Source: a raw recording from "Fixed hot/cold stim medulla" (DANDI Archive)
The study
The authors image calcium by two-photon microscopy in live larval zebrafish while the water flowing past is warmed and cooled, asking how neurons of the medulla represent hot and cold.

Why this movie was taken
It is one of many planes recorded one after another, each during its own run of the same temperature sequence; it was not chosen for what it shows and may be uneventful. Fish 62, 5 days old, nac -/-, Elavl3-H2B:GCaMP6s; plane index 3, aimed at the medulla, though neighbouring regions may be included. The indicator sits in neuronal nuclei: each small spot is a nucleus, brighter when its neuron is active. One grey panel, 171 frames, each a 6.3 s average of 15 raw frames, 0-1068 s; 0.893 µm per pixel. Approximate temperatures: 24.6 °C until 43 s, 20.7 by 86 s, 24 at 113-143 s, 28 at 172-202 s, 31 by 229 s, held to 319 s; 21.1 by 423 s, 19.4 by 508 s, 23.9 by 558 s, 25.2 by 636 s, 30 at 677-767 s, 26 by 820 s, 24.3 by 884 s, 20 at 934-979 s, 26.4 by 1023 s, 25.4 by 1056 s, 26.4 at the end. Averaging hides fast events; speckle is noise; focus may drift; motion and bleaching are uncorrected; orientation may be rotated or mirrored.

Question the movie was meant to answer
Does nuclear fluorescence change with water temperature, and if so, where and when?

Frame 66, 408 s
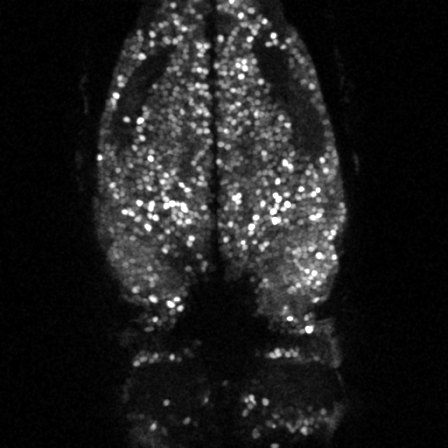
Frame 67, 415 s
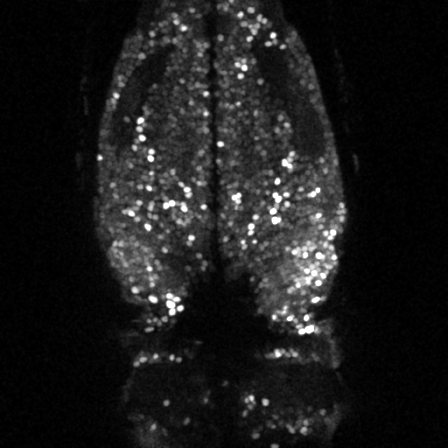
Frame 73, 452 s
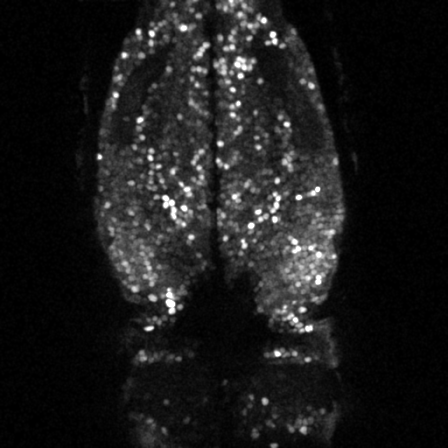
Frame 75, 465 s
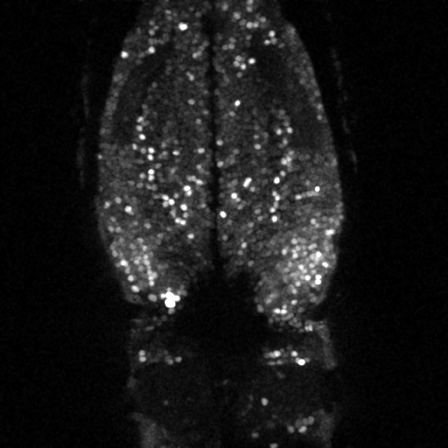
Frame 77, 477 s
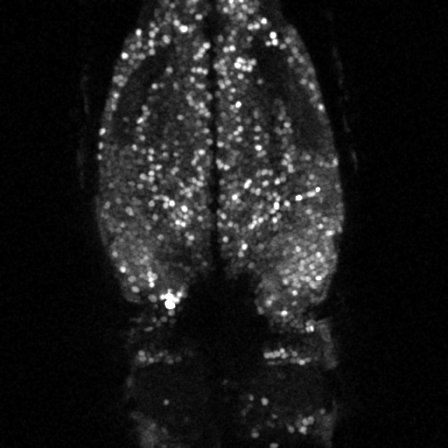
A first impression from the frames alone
A one-sided medial cerebellar cluster switches on with the volley and stays on for about two minutes. Seen: this clump is inconspicuous before 402 s, brightens at 408 s, is among the brightest objects in the tissue from 415 to 528 s through several medial bursts and small level changes, and is dim at 547 s. A rim group on the other side is bright at 415-427 s but fades much sooner. Seen: the clump is not comparably bright at 69-88 s or 911-974 s, so cold alone does not explain it. Inference: a long-lasting, lateralised state left by the volley, such as persistent firing, a neuromodulatory plateau or a motor bias. Calcium overload in stressed cells is a less interesting alternative. The cell type is unknown.

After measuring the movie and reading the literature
Cerebellar rim neurons fire in one cold period only
In one recording of one larval zebrafish, 22 neurons on both sides of what is probably the front edge of the cerebellum were silent in two mild coolings but switched on during the single large cooling from hot water, and two of them on the left stayed on for about two minutes; whether the cooling caused this is untested.

First, what is missing: the large cooling was given once in this plane, behaviour was not recorded, and no other movie shows this spot at this depth. Cause is therefore untested.

The activity is real. Two nuclei at the inner front edge of the left lobe, probably cerebellum, rise at 408-414 s from a flat baseline and stay above half-maximum until 528-534 s. They are recognisable but dim before and after. They fade with half-lives of 3-5 s, in the range of briefly active neighbours, so one discharge could not have kept them bright for two minutes. Display clipping and 6.3 s averaging could merge separate bursts into a plateau; they could not create the difference between cold periods.

The wider pattern corrects the first reader. On both sides, 22 of 24 active rim nuclei took part only in the second cold period, against 15 of 214 elsewhere. An unbiased scan of the field picked the rim: up to 11 of 11 per window there, at most 4 of 12 outside. Left and right have the same median duration, 44 s. Only 3 of 22 stay on for 94 s or more, two left and one right. Long activity is common elsewhere too (19 of 238 active nuclei overall), so only its combination with exclusivity is special. Onsets spread over about 45 s with two stragglers. A one-sided state or motor bias is not supported.

Focus moved, especially after the event: the rim image then matches cold 1 at only 0.57. But cold 1 and cold 3, when the rim was silent, match at 0.83, and 19 of 22 nuclei are visible in both. Quiet nuclei change by about 6% with temperature, which rules out the indicator itself.

Absolute cold is not a sufficient trigger: the cells came on near 22 C yet were silent at 20 C late in the run. The large fall from 31 C fits, but so does a chance struggle or arousal at the tissue-wide 408 s peak; cold 2 was also longest and deepest. I rate the two about equal. Calcium overload is less likely because the cells recover fully, though a wave was not excluded.

Fish 94 shows other local groups active only in its large cooling. This suggests that such selectivity is not peculiar to this rim.

The nearest paper opened, PMC8996001, reports a tissue-wide calcium surge on cooling to 11 C. Left as new is a local, bilateral patch near 22 C with a persistent minority, seen in one fish. The source paper was not found. Repeating the large ramp in this plane with tail recording and lower gain would decide.

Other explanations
1. Chance struggle, escape or arousal during this ramp. For: burst at 408 s, one large ramp, no tail or eye record; no other same-fish plane shows a group like it. Against: rim outlasts the burst, but a decaying state would too. Probability 0.4.
2. Depth entry/exit. Against: 19 of 22 rim nuclei are visible in both cold 1 and cold 3 (baseline at least 0.05); rim image matches 0.83 between those periods, where they are silent; core nuclei change about twofold with depth but at least fivefold in the event. For: 3 of 22 are too faint to exclude, and depth shifts as the water warms. 0.04 for the patch as a whole.
3. Calcium overload or spreading depolarisation. For: PMC8996001. Against: full recovery. Onset against position shows no significant gradient (Spearman p 0.09-0.55; 8 and 14 nuclei, low power), so a wave is not shown and not excluded. 0.1.
4. Temperature effect on the indicator. Against: 70 quiet nuclei change by at most about 6% across warm and cold periods. Below 0.02.
5. Lateralised state or motor bias. Against: both sides recruited, equal medians. For: the two longest cells are left, outlasting the right by about 30 s; the plane cuts the lobes differently. 0.05.

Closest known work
PMC8996001 (nearest; opened, passages only): nuclear-GCaMP6s larvae show a wide-spread calcium surge in pretectum and hindbrain when cooled to 11 C. Same: cooling-evoked nuclear calcium rise, hindbrain plane reaching the cerebellum. Differs: much colder, tissue-wide. Left as new: a local rim patch, at about 22 C, absent from smaller coolings, with a persistent minority.
PMC4584246 (opened, passages only): bistable Purkinje neurons with tonic up states in awake larvae; no temperature stimulus, and cell type here unknown.
PMC12151342 (opened; hits only in references): temperature processing with motor feedback; nothing on this seen.
PMC6557330 (abstract only): nucleus isthmi in prey pursuit; anatomical lead only.
PMC5985529, PMC7299501: not available to open; untested leads.

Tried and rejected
Depth artefact. Slow indicator decay. Indicator temperature effect (70 quiet nuclei). Group left-right difference in duration. Chosen-window bias (269-window scan). Threshold dependence. Nuclei exclusive to cold 1 or cold 3: 0 and 1 in the field, none at the rim; this is a weak control because cold 2 is the strongest epoch. Travelling wave: no gradient found, underpowered. Same rim in plane 7 of this fish: a deeper view, its bright border cells also respond in cold 1 and 3. Planes 16 and 18 analysed numerically only. Not possible here: tail or eye record, a repeat of the large ramp in this plane, unclipped data.

